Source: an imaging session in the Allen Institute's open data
# One neuron earns water at its resting pace while its neighbours change around it

For sixteen minutes, a single neuron near the surface of a mouse's motor cortex controlled the animal's access to water. It won 68 of 96 trials, yet on average it burst no more often than it had at rest. The large changes happened in other cells. Three that had been nearly silent became active a quarter of the time, and a group of five surged together repeatedly, coinciding with the rewarded neuron mainly around the moment of reward.

Later, a laser was used to drive cells in the same patch. One member of that five-cell group turned out to brighten 50 to 70 milliseconds after strong bursts in either of two other cells, as a synaptic partner might. The laser also appears to have injured several neurons, and the recording caught the moments at which they lost control of their calcium.

## The circuit and the experiment

The upper layers of motor cortex combine sensory and internal signals and pass them to the deeper neurons that influence movement. A brain-computer interface tests how flexible this circuit is, by making reward depend on one chosen cell, the conditioned neuron. In published work with this task, mice typically raise that cell's activity within tens of trials, while most surrounding cells change little from early to late trials (Daie and colleagues, bioRxiv 2026, PMC12991118).

Here the subject was an adult female mouse, head-fixed in a tube. The cells lay 100 micrometres deep in primary motor cortex, around the top of layer 2/3. The mouse was bred to make a calcium indicator and the light-gated channel ChRmine in excitatory neurons. It had also received a virus carrying a second indicator that can label any neuron, so some of the recorded cells may be inhibitory.

Twenty hand-picked cells, at unknown distances from one another, were imaged 58 times a second through four minutes of rest and then the task. Activity is given as ΔF/F, the brightening relative to baseline, where 1 means a doubling. A "burst" is a brief calcium rise, presumably caused by several spikes.

On each trial a water spout withdrew and a tone sounded. Whenever the conditioned neuron's brightness exceeded a threshold, the spout stepped closer, usually about a tenth of a second later. Thirteen steps within ten seconds, about 6 millimetres, let the mouse lick for water. All measurements below come from this one session, and work by others is cited as such.

## The conditioned neuron

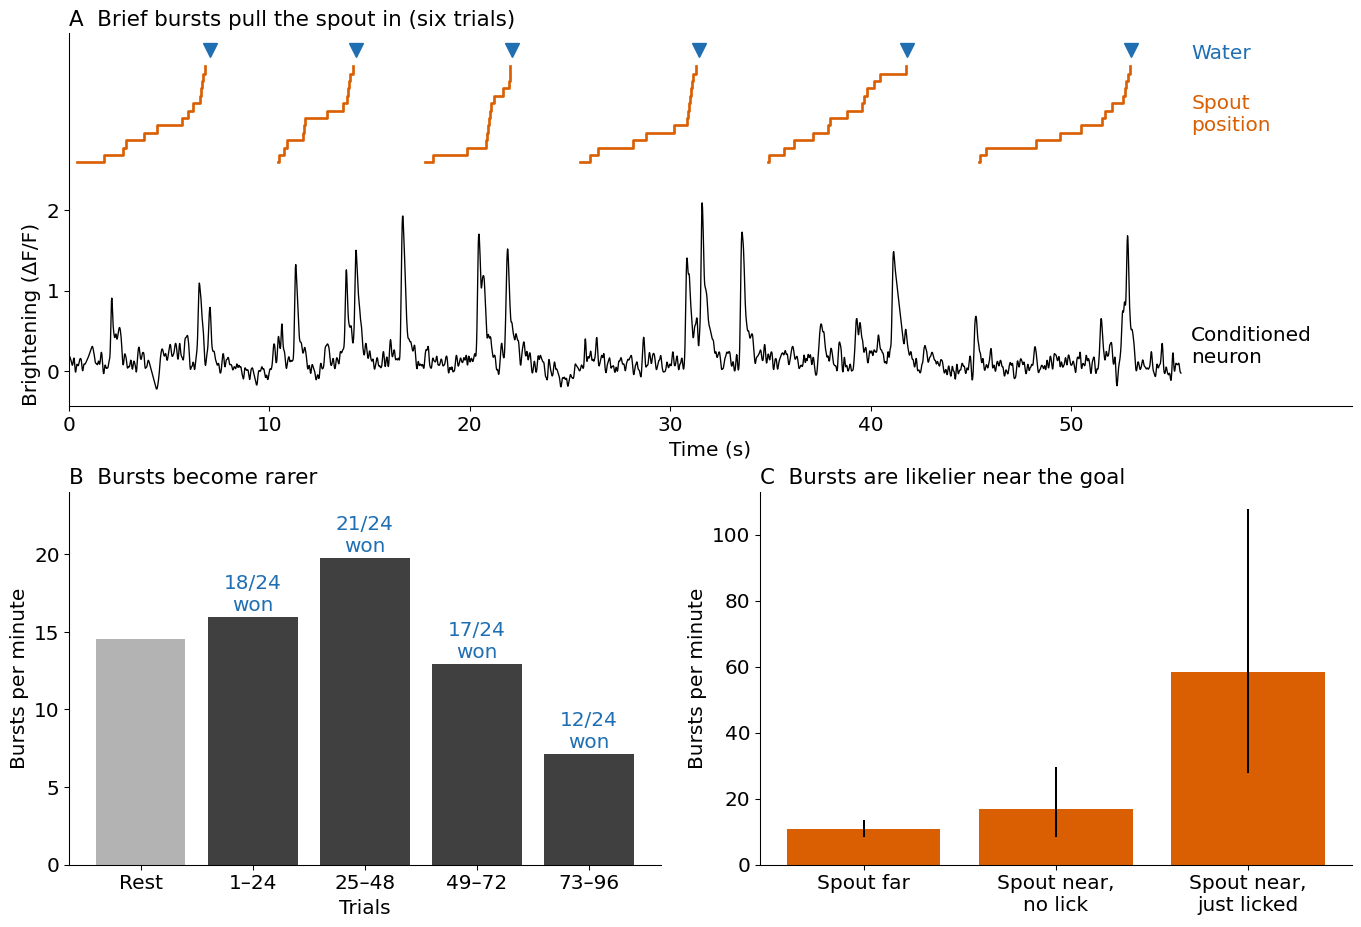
**It won without a lasting increase in activity.** The conditioned neuron was a sparse, fast cell. It produced 213 bursts during the task, with a median size of 1.4 ΔF/F. A burst peaked in under 0.1 second and fell by half in another 0.2 second. Bursts and their tails filled 12% of trial time but delivered 60% of the spout's steps. In 84% of wins, a burst began in the last second before the spout arrived (panel A).

The cell burst 14.6 times per minute at rest and 13.6 times per minute in the task. Task bursts were about a fifth larger, but average ΔF/F was unchanged. The cell burst 13.1 times per minute while it could move the spout and 13.2 times per minute while it could not. Its activity would have won about 68% of trials had they started at random nearby times, against the 71% actually won. Its resting activity, played through the same reward rule, would have won roughly 80 to 95%, or about 65% without the help of a slightly brighter baseline.

One stretch does look like learning. The spout was made less sensitive around trial 12, and the mouse won only 9 of the next 17 trials. It then won 23 of 24, as the burst rate rose from 11 to 21 per minute. But this only restored the pace of the first eleven trials, and the cell had shown nearly the same swing during rest, from 11 to 20 per minute, with no reward on offer. A short-lived adaptation cannot be separated from an ordinary change of state. The simplest explanation is that the cell's natural activity already paid well, leaving little pressure to change.

**It faded late, along with its neighbours.** Across the four quarters of the task, the cell burst 16, 20, 13 and 7 times per minute, and the mouse won 18, 21, 17 and 12 of 24 trials (panel B). Bursts became rarer but kept their size, at 1.5 ΔF/F in the first quarter and 1.4 in the last. The threshold was lowered during the second half, and the spout increasingly crept forward on small fluctuations and measurement noise. Steps taken outside bursts rose from 26% to 62%, so late wins overstate what the neuron was doing.

The twenty cells were dimmer on average in the last quarter than in the first, by a median of 17%. Some of this may be bleaching or sideways drift, since the conditioned neuron's baseline fell by 8%. But the average focus moved by only about half a micrometre, and dimming of that size would not halve the number of full-sized bursts. Falling arousal or thirst is a reasonable guess, although the mouse still collected every reward it earned.

**It was more likely to burst when the spout was nearly there.** With the spout far away, the cell started 11 new bursts per minute. Once the spout had made at least nine of its thirteen steps, the rate was 25 per minute. These counts leave out bursts that came within a second of an earlier one. Some such difference could arise simply because an active spell both moves the spout and produces more bursts. Randomly timed trials, however, gave a ratio of only about 1.1, against the observed 2.3. A stricter comparison gave 1.8 and was only just significant (p = 0.04).

Much of the effect went with early licks (panel C, with 95% intervals). The mouse often reached the spout with its tongue just before the final step. In the second after such a lick, the cell burst at 58 per minute. With the spout near but no lick, it burst at 17 per minute, not clearly above the far rate. These two figures rest on only 10 and 12 bursts. Licking alone was not enough, however. While the mouse drank, at about eight licks a second, the cell started only about 9 new bursts per minute.

This suggests a feedback loop that runs through the animal. The neuron brings the spout close, and the first reach for it, or the expectation of water, excites the neuron again. Such a loop would finish trials without any change in the cell's synapses. It remains a hypothesis, because the spout never approached independently of the cell.

## The neighbours

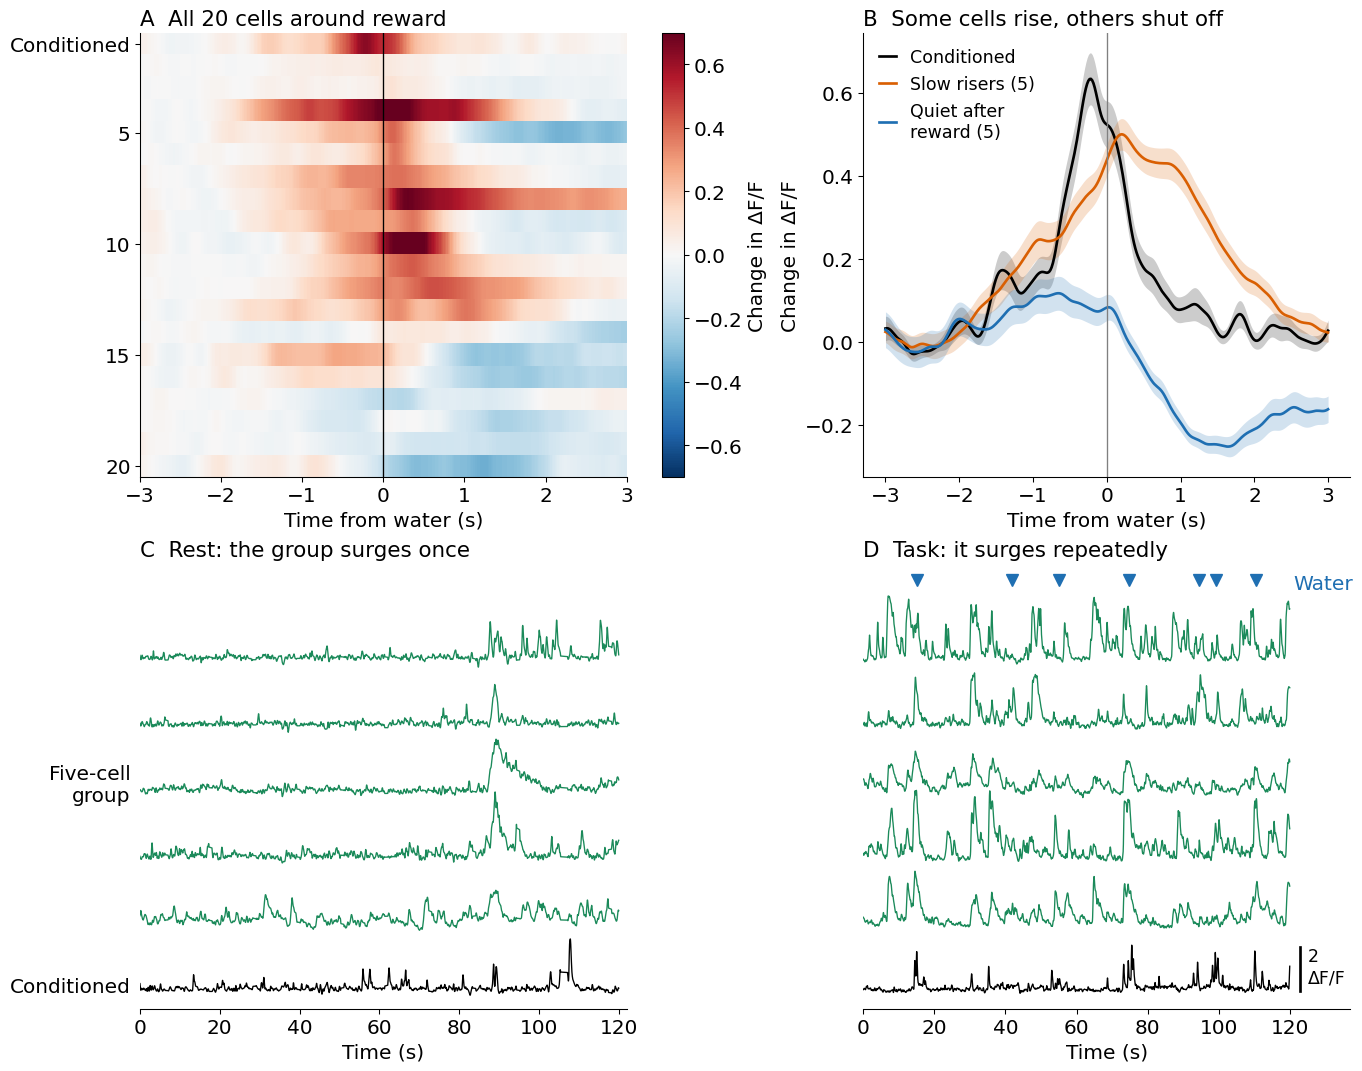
**Reward divides the population.** Eleven of the twenty cells, including the conditioned neuron, brightened by 0.22 to 0.69 ΔF/F around the moment of reward, more than randomly shifted reward times could explain (panel A). The conditioned neuron peaked 0.2 second before the water, as the task requires. The other ten peaked between 0.1 and 1 second after it. Several had begun climbing more than a second earlier, so they were not simply responding to water (the slow risers in panel B).

Five cells, including one of those eleven, went quiet after reward. Between one and two seconds after the water, as the lick bout was ending, they fell 0.16 to 0.29 ΔF/F below their earlier level. One was strongly active for 16% of the two seconds before reward and essentially never in this later window. The start of a trial had less effect, raising two cells by about 0.2 ΔF/F and barely moving the conditioned neuron.

Background glow is too small to account for the reward responses, since two nearly silent cells brightened by only 0.06. The brain did shift slightly during licking, but measured motion accounted for a median of only 9% of a cell's variance. The likely source is a change in the animal's actions, from waiting and reaching to drinking, with each action engaging different cells. The cells that shut off may lose their excitatory drive or be inhibited by the ones that rise. Calcium signals cannot distinguish the two.

**The task wakes a group that coincides with the conditioned neuron mainly around reward.** Several cells changed far more between rest and task than the conditioned neuron did. Three cells that were strongly active (above 0.75 ΔF/F) for just 0.1 to 3.5% of rest were strongly active for 23 to 25% of the task. Another went the opposite way, from 27% to 7%. The conditioned neuron barely moved, from 4% to 5%. Three further cells were not sparse in either state and wandered continuously between high and low levels, as steadily firing interneurons might.

The clearest collective event was a surge in five cells, lasting about two seconds (panels C and D). It occurred 64 times in the task, about four times a minute, and once in the four minutes of rest. Surges also faded late, with 21, 17, 19 and 7 in successive quarters. The average correlation among the five was 0.45 in the task, 0.2 to 0.3 over the whole of rest and 0.05 before that single surge. The group was recognised from its task activity, which flatters this contrast. However, the same five cells all joined the one resting surge, so they could act together before the task began.

Shared responses to the tone, spout and reward did not hold the group together. With those set aside, its correlation was still 0.45, and with motion and background glow set aside it was 0.40.

The conditioned neuron burst within a second of at least half of all surges, where chance would give about a third. The excess came almost entirely from the 38% of surges that fell within 1.5 seconds of a reward (chance, 21%). During the other surges it burst about a quarter of the time, close to chance for those periods. Because bursts are what earn rewards, this split cannot show whether the group sometimes helps drive the neuron or merely reacts to the approaching spout.

The wider pattern of which cells fluctuated together also changed. Two-minute stretches of the task resembled each other (a correlation of 0.62 between patterns), as did the two halves of rest (0.49). Task and rest resembled each other much less (0.23).

The surges were present from the first trials, and probably reflect a shared input tied to body movement or arousal rather than learning. The resting surge coincided with a lasting shift in focus of about a micrometre, as if the mouse had changed posture. Movement signals are known to be widespread in the mouse brain and strongest in motor regions (Nature Neuroscience 2025, PMC12779545). One guess is that the mouse was making repeated efforts that drove this group well and the conditioned neuron only sometimes. Body movements were not measured here, so this could not be tested.

## A cell that follows strong bursts

About twelve minutes after the task, a second laser began stimulating groups of four targets, one group every 1.1 seconds. Twenty cells were monitored, five of them carried over from the task. The conditioned neuron was not among them. Ten cells gave repeated large bursts, with a median size of about 2 ΔF/F. In the first four minutes, 94% of these began within 150 milliseconds of a common beat matching the laser's, where chance would give 27%. The individual pulse times and targets are unknown, so stimulation is inferred from this rhythm.

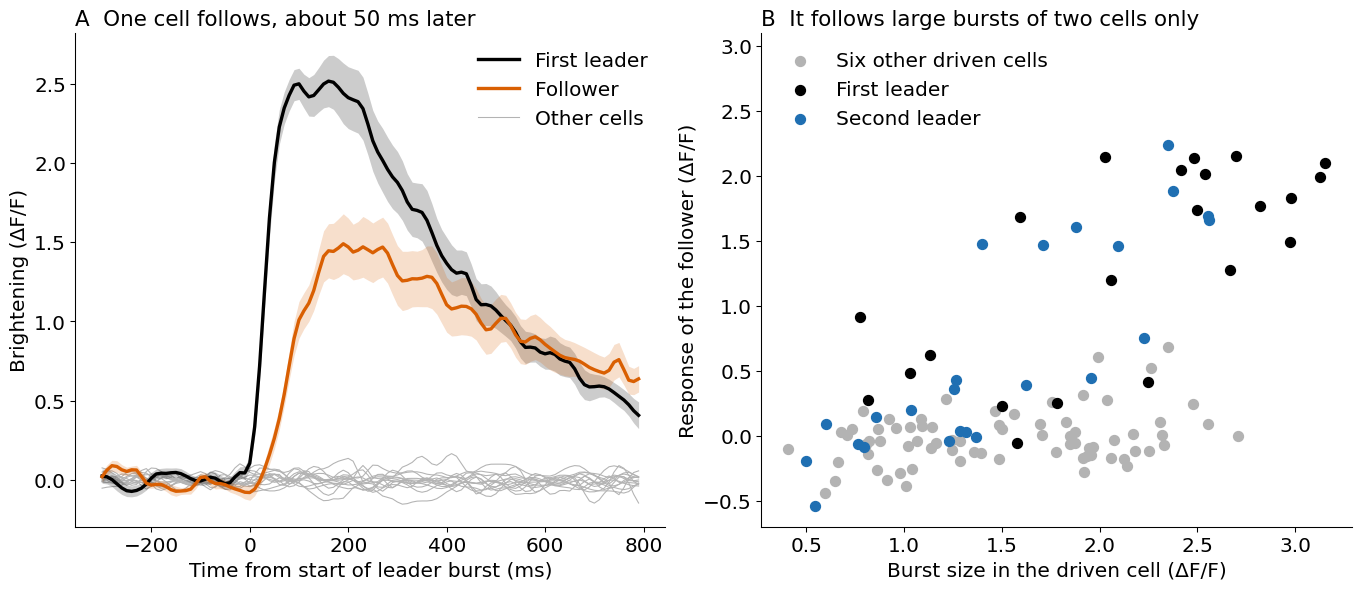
**Most driven cells had no visible effect on the others, but two had followers.** Eight cells behaved like direct targets, rising abruptly on the beat. Of 120 pairings between one of these and another monitored cell (leaving out four with unstable baselines), 117 showed no average rise above 0.15 ΔF/F. The other three showed responses of 0.4 to 1.3.

One follower accounted for two of those pairs. It reached half its peak 50 milliseconds after one leader did (95% interval 40 to 60; panel A) and 70 milliseconds after a second. It also rose more slowly, so the lag at the very start was shorter, about 35 milliseconds for the first leader. The second leader had another follower, which lagged by about 60 milliseconds. Each image took 19 milliseconds, so the order of scanning cannot produce these delays.

The main follower responded mostly to strong bursts (panel B). It at least doubled in brightness after 19 of the 23 larger bursts in its leaders, but after only 3 of the 23 smaller ones. It never did so after 31 comparably large bursts in the six other driven cells. About a quarter of its own large bursts came with neither leader, so something else could also set it off. Leaders and follower shared no frame-to-frame noise, so they were not one cell seen twice.

A delayed response that depends on burst strength is what a facilitating synapse would produce, one that grows stronger with each successive spike. In brain slices, pyramidal cells excite somatostatin-expressing interneurons in this way, so that a rapid train of spikes recruits delayed inhibition (Nature Communications 2018, PMC6173769). The follower may be such an interneuron. It belonged to the five-cell surge group and had the largest rise at reward of any cell, which would suit a neuron that pools local excitation. It was only weakly correlated with its second leader during the task (0.17), so that cell was not its main everyday driver.

There are good reasons for caution. Stray laser light could weakly excite a nearby cell and make it fire late, especially on the pulses that drove the leader hardest, and other targets were lit at the same moment as each leader. A study that stimulated single pyramidal cells in mouse visual cortex found followers to be rare, as here, but weakly driven. It found none among identified interneurons, although it cites earlier work in which about 30% of nearby somatostatin cells followed (Meyer and colleagues, 2018, PMC5911487). The delay and selectivity are measured. The synapse and the cell type are guesses.

## Four cells lose control of their calcium

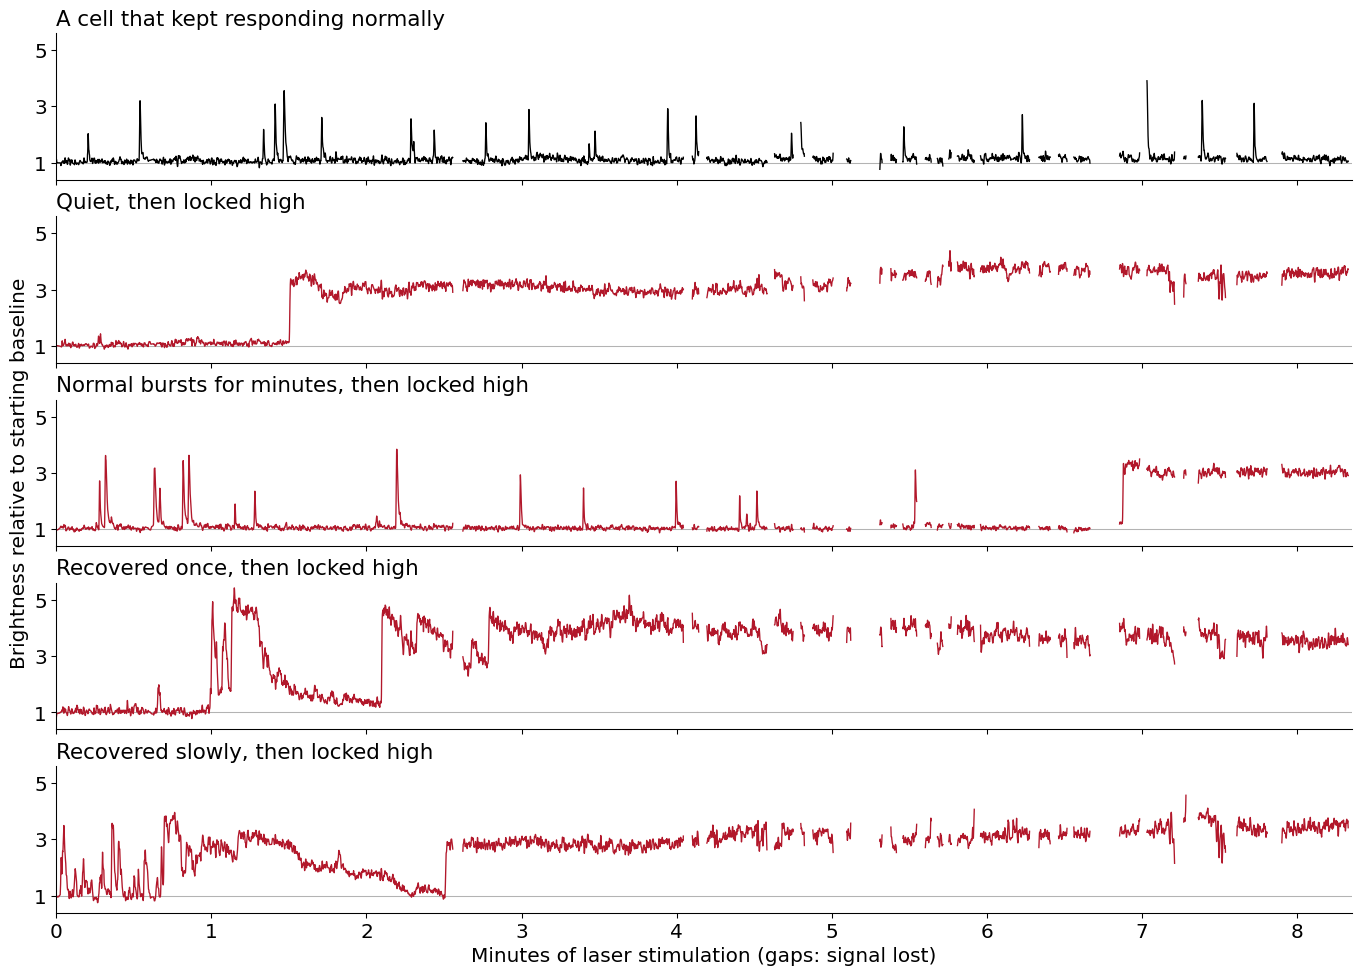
**Calcium failure was abrupt, and twice it was preceded by a recovery.** A normal evoked burst fell by half in 0.2 to 0.4 second. Four of the twenty cells instead jumped, within a fraction of a second, to a level from which they never came down. This happened about 90, 126, 151 and 413 seconds into stimulation. They ended at 3.0 to 3.5 times their starting brightness, and the first stayed high for the remaining 6.8 minutes. Three of the four jumps came within about 0.1 second of the inferred laser beat.

Their histories differed. One had been almost silent. One had produced normal, brief bursts for more than five minutes. The other two had each been thrown into a high-calcium state earlier and had worked their way back to near baseline, over roughly a minute and a minute and a half, before another jump left them there for good.

This was not a general brightening of the image. Thirteen cells ended within about 15% of their starting level, and some kept bursting normally. The remaining three climbed in stages to about twice their starting brightness, perhaps through milder injury or light from injured neighbours. The imaging signal also cut out repeatedly later in the block, but three of the four cells had failed before the first interruption. The experimenter's notes record that stimulation was stopped early because it was causing lesions.

The probable mechanism is that a laser pulse breaches the cell membrane and lets calcium in faster than pumps can remove it. In cultured neurons, a cutting laser at excessive power likewise leaves cells with saturated calcium signals that no longer follow network activity (Molecules 2016, PMC6274492). The two recoveries suggest that a neuron in the living brain can reseal and clear such a load within a minute or two, but may not withstand a repeat. Whether these cells died is unknown. The injuries came after the task and cannot explain its results, but they mean that the follower responses were measured in tissue that was being damaged.

## What this session adds

A respectable success rate in a brain-computer interface need not mean that the controlling neuron has changed. Here, existing bursts, a forgiving threshold and perhaps a push as the mouse reached for the spout were enough. Going from rest to task strongly altered which other cells were active and which were active together, while the rewarded neuron kept its average pace. These twenty cells were chosen by hand, so their proportions do not describe motor cortex as a whole.

